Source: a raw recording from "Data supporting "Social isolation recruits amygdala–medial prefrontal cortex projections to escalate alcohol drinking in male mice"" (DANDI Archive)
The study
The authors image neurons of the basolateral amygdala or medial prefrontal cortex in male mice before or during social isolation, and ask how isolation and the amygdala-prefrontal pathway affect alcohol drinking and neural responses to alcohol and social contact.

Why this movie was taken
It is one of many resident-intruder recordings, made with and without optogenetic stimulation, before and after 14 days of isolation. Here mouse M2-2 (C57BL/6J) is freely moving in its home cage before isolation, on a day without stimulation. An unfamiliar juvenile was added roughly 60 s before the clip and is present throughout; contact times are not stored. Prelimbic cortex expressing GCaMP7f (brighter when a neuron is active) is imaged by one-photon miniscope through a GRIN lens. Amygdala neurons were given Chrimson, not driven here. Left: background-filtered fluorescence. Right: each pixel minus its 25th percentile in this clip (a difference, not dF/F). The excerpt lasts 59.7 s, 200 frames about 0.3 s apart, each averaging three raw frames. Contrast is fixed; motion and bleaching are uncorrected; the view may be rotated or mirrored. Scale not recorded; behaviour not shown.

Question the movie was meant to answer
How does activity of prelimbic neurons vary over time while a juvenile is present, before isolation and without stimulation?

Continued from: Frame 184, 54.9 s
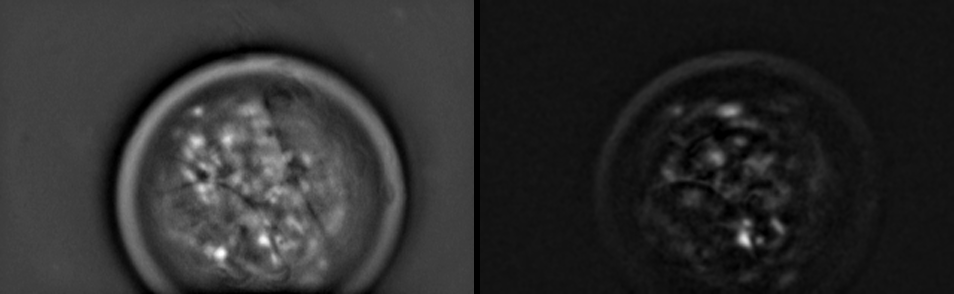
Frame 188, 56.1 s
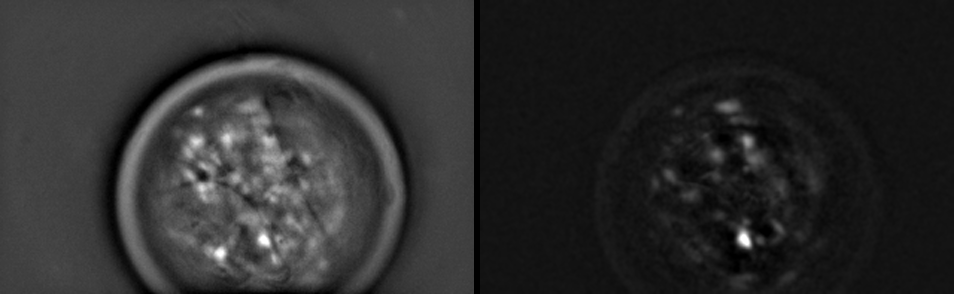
Prelimbic activity narrows to two strong neurons, one beside the lower oblique vessel and one newly active below the elongated upper patch. The upper soma is faint at 54.9 s, rises most between 54.9 and 55.5 s, peaks around 55.8 s and then dims slightly. A rise this fast suggests a compact spike burst rather than the slow ramps seen earlier. It lies about one soma's width from the cell that peaked near 52.2 s, which goes on fading undisturbed, so it is a close neighbour rather than the same cell firing again.

The lower cell keeps climbing and becomes saturated only by about 55.8 s, while its dark surround deepens, so its spike train has probably continued. The elongated neighbour toward the vessel dims, which again argues against one drive sustaining both. The upper patch and the blurred soma also weaken slowly, consistent with tapering spiking or slow clearance.

As the lens-rim signal and dark vessel lines fade, most of the uncertain central texture and the smallest lower spot fade too, so both were probably largely movement. The new upper burst grows during this settling, making movement a weaker explanation for it.

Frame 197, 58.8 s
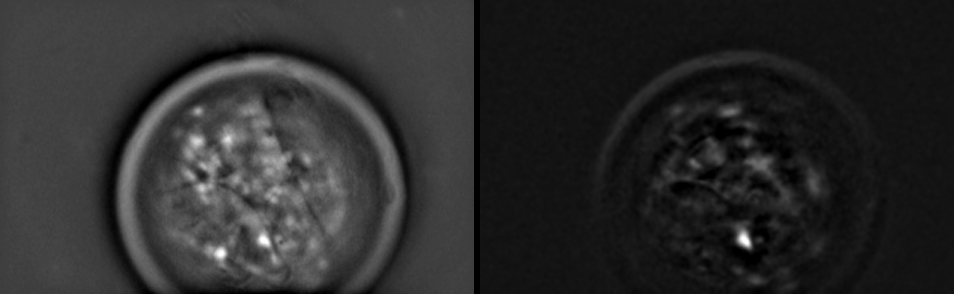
Prelimbic activity keeps narrowing onto the neuron beside the lower oblique vessel as the recent upper burst decays. The soma below the elongated upper patch is still bright at 56.4 s, clearly dimmer by 57.0 s and weak by 58.8 s. A fade over about 2 s with no rebound fits a compact burst that has ended, with calcium being pumped out. The blurred soma next to it peaks later, near 57.0 s, and has lost only about a third by 58.8 s, so the two are separate cells with different bursts.

The lower neuron reaches its own peak at about 57.0 s. Its saturated core then shrinks markedly by 58.8 s, to roughly 80% of peak signal, so its spiking is easing. Its elongated neighbour is nearly lost by 57.0 s.

A diffuse patch near the far lens margin strengthens through 58.2 s, perhaps defocused cells or neuropil. The left-central signal broadens at 57.9 s and again at 58.8 s, each time with a brighter lens rim, so tissue shift contributes there. The compact soma beside it, above the vessel-side cell, behaves differently: it builds from about 57.3 s and is no dimmer when the shift relaxes at 58.2 s, which suggests a newly active neuron.

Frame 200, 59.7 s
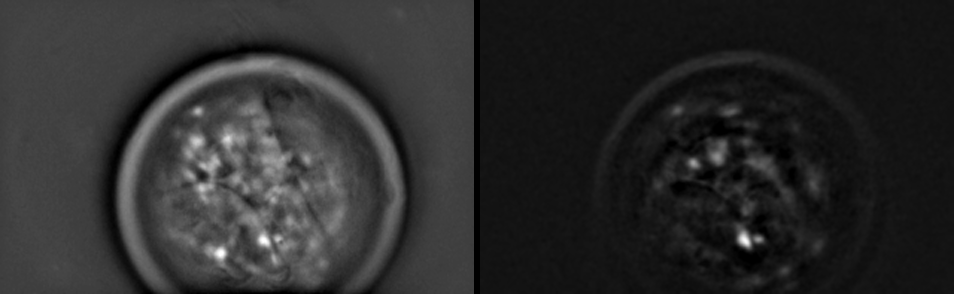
Prelimbic activity begins to spread again just as the clip ends, with small cells joining the neuron beside the lower oblique vessel. That neuron has almost left saturation and is down to about 70% of its peak, so its spike train is easing or over. Immediately beside it, toward the vessel, a small soma is faint until 59.1 s and then brightens steadily through 59.7 s, while its bright partner does not. It sits where the first member of the pair that fired at 15-18 s lay, nearer than the elongated neighbour, so that earlier cell is probably firing again.

In the upper left, the compact soma above the vessel-side cell brightens further from 59.4 s, and the broad signal next to it gains a bright lower lobe. The tissue is drifting back toward its usual position as they rise, so recruitment explains them better than movement. A weak spot above the dominant cell is less certain.

The blurred central patch eases slightly. The minute thus ends as it began, with sparse, shifting activity whose relation to the juvenile remains unknown.

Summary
Prelimbic neurons integrate amygdala, thalamic and hippocampal input. Their spikes admit calcium, which brightens GCaMP7f until it is pumped out. Throughout this minute a small, changing subset was active: of about 50 sites that fired at some point, 4 to 12 were raised at any moment.

The vessel-side neuron led at 0-2.4 s while already fading, and the central cell peaked near 5 s. An upper lens-edge cell followed at about 14 s, then a pair beyond the lower oblique vessel at 17-18 s and separated cells near 21-22 s. A cell beside the oblique vessel dominated from about 30.6 s, peaking near 34.5 s, and its small neighbour peaked near 40.5 s. Two central cells shared activity at 46-47.7 s, before a brief upper burst (55.2-57 s) and a lower neuron that rose from 53.4 s to a peak near 57 s.

Unsaturated signals typically halved in about 2.4 s, from 1.2 s in the briefest to 5 s or more. The slow ones probably reflect spike trains that tapered, though large calcium loads or high indicator levels could also slow clearance. Thin, parallel lines that brightened with somata probably were dendrites. Brain movement recurred but was tiny; it produced arcs and crossed lines, and could not account for the main soma signals.

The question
The movie answers partly. Activity stayed sparse and varied mainly through turnover: different neurons led at 0.0, 11.7, 30.6, 47.7 and 59.7 s, mean tissue signal stayed nearly level, and no population-wide burst or sustained rise or fall was visible. Overlapping neighbours usually separated later, as at 30.6-33.0 s and 44.4-47.7 s, which argues against one drive controlling them all. Turnover was not simply new cells, since several sites fired again after long pauses.

The clearest events are the vessel-side cell (0-2.4 s), the dominant cell (30.6-38.7 s) and the lower neuron (54.9-59.7 s). Overlapping blur, defocused cells and display saturation still prevent firm cell counts, and firing rates cannot be read from fluorescence alone. Without contact times or a juvenile-free period, nothing here can be attributed to social contact, and one clip cannot show an effect of isolation.

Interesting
1. Individual cells returned. The elongated soma by the lower vessel fired at 2.4, 12 and 53.4 s and weakly near 31.8 s; the small cell beside the dominant neuron at 28.5, 33.9, 40.5 and 46.5 s; the upper lens-edge cell at 13-18 s and again from 34.8 s. By contrast, neighbouring cells started within 3 s of each other no more often than shuffled positions predict (11% against 10%), so the apparent local sequences may be chance. Recurrence is fairly sure, its cause unknown. Behaviour-aligned, demixed traces would show whether repeated inputs or intrinsic rhythms bring cells back.

2. Somata above the vessel-side and central cells are bright together near 10.8-11.7 s and again at 59.7 s, which could mark a recurring ensemble. Movement cannot explain either rise, but confidence is low: the first soma also fired at 26.7 and 48-51 s without a clear burst in the second, and at 59.7 s the brightest part of the second signal is a different spot. Longer recordings would test co-activation against chance.

3. One soma near the lower lens edge is bright in the filtered view throughout, yet nearly absent from the difference view. It may fire tonically, overexpress GCaMP7f, be unhealthy or be autofluorescent. In the same mouse after isolation, where the vessels align well, no comparably bright soma lies at that place. Permanent autofluorescence is therefore less likely, unless the focal depth changed. Following it across days, silencing activity, and histology for nuclear GCaMP filling would help.

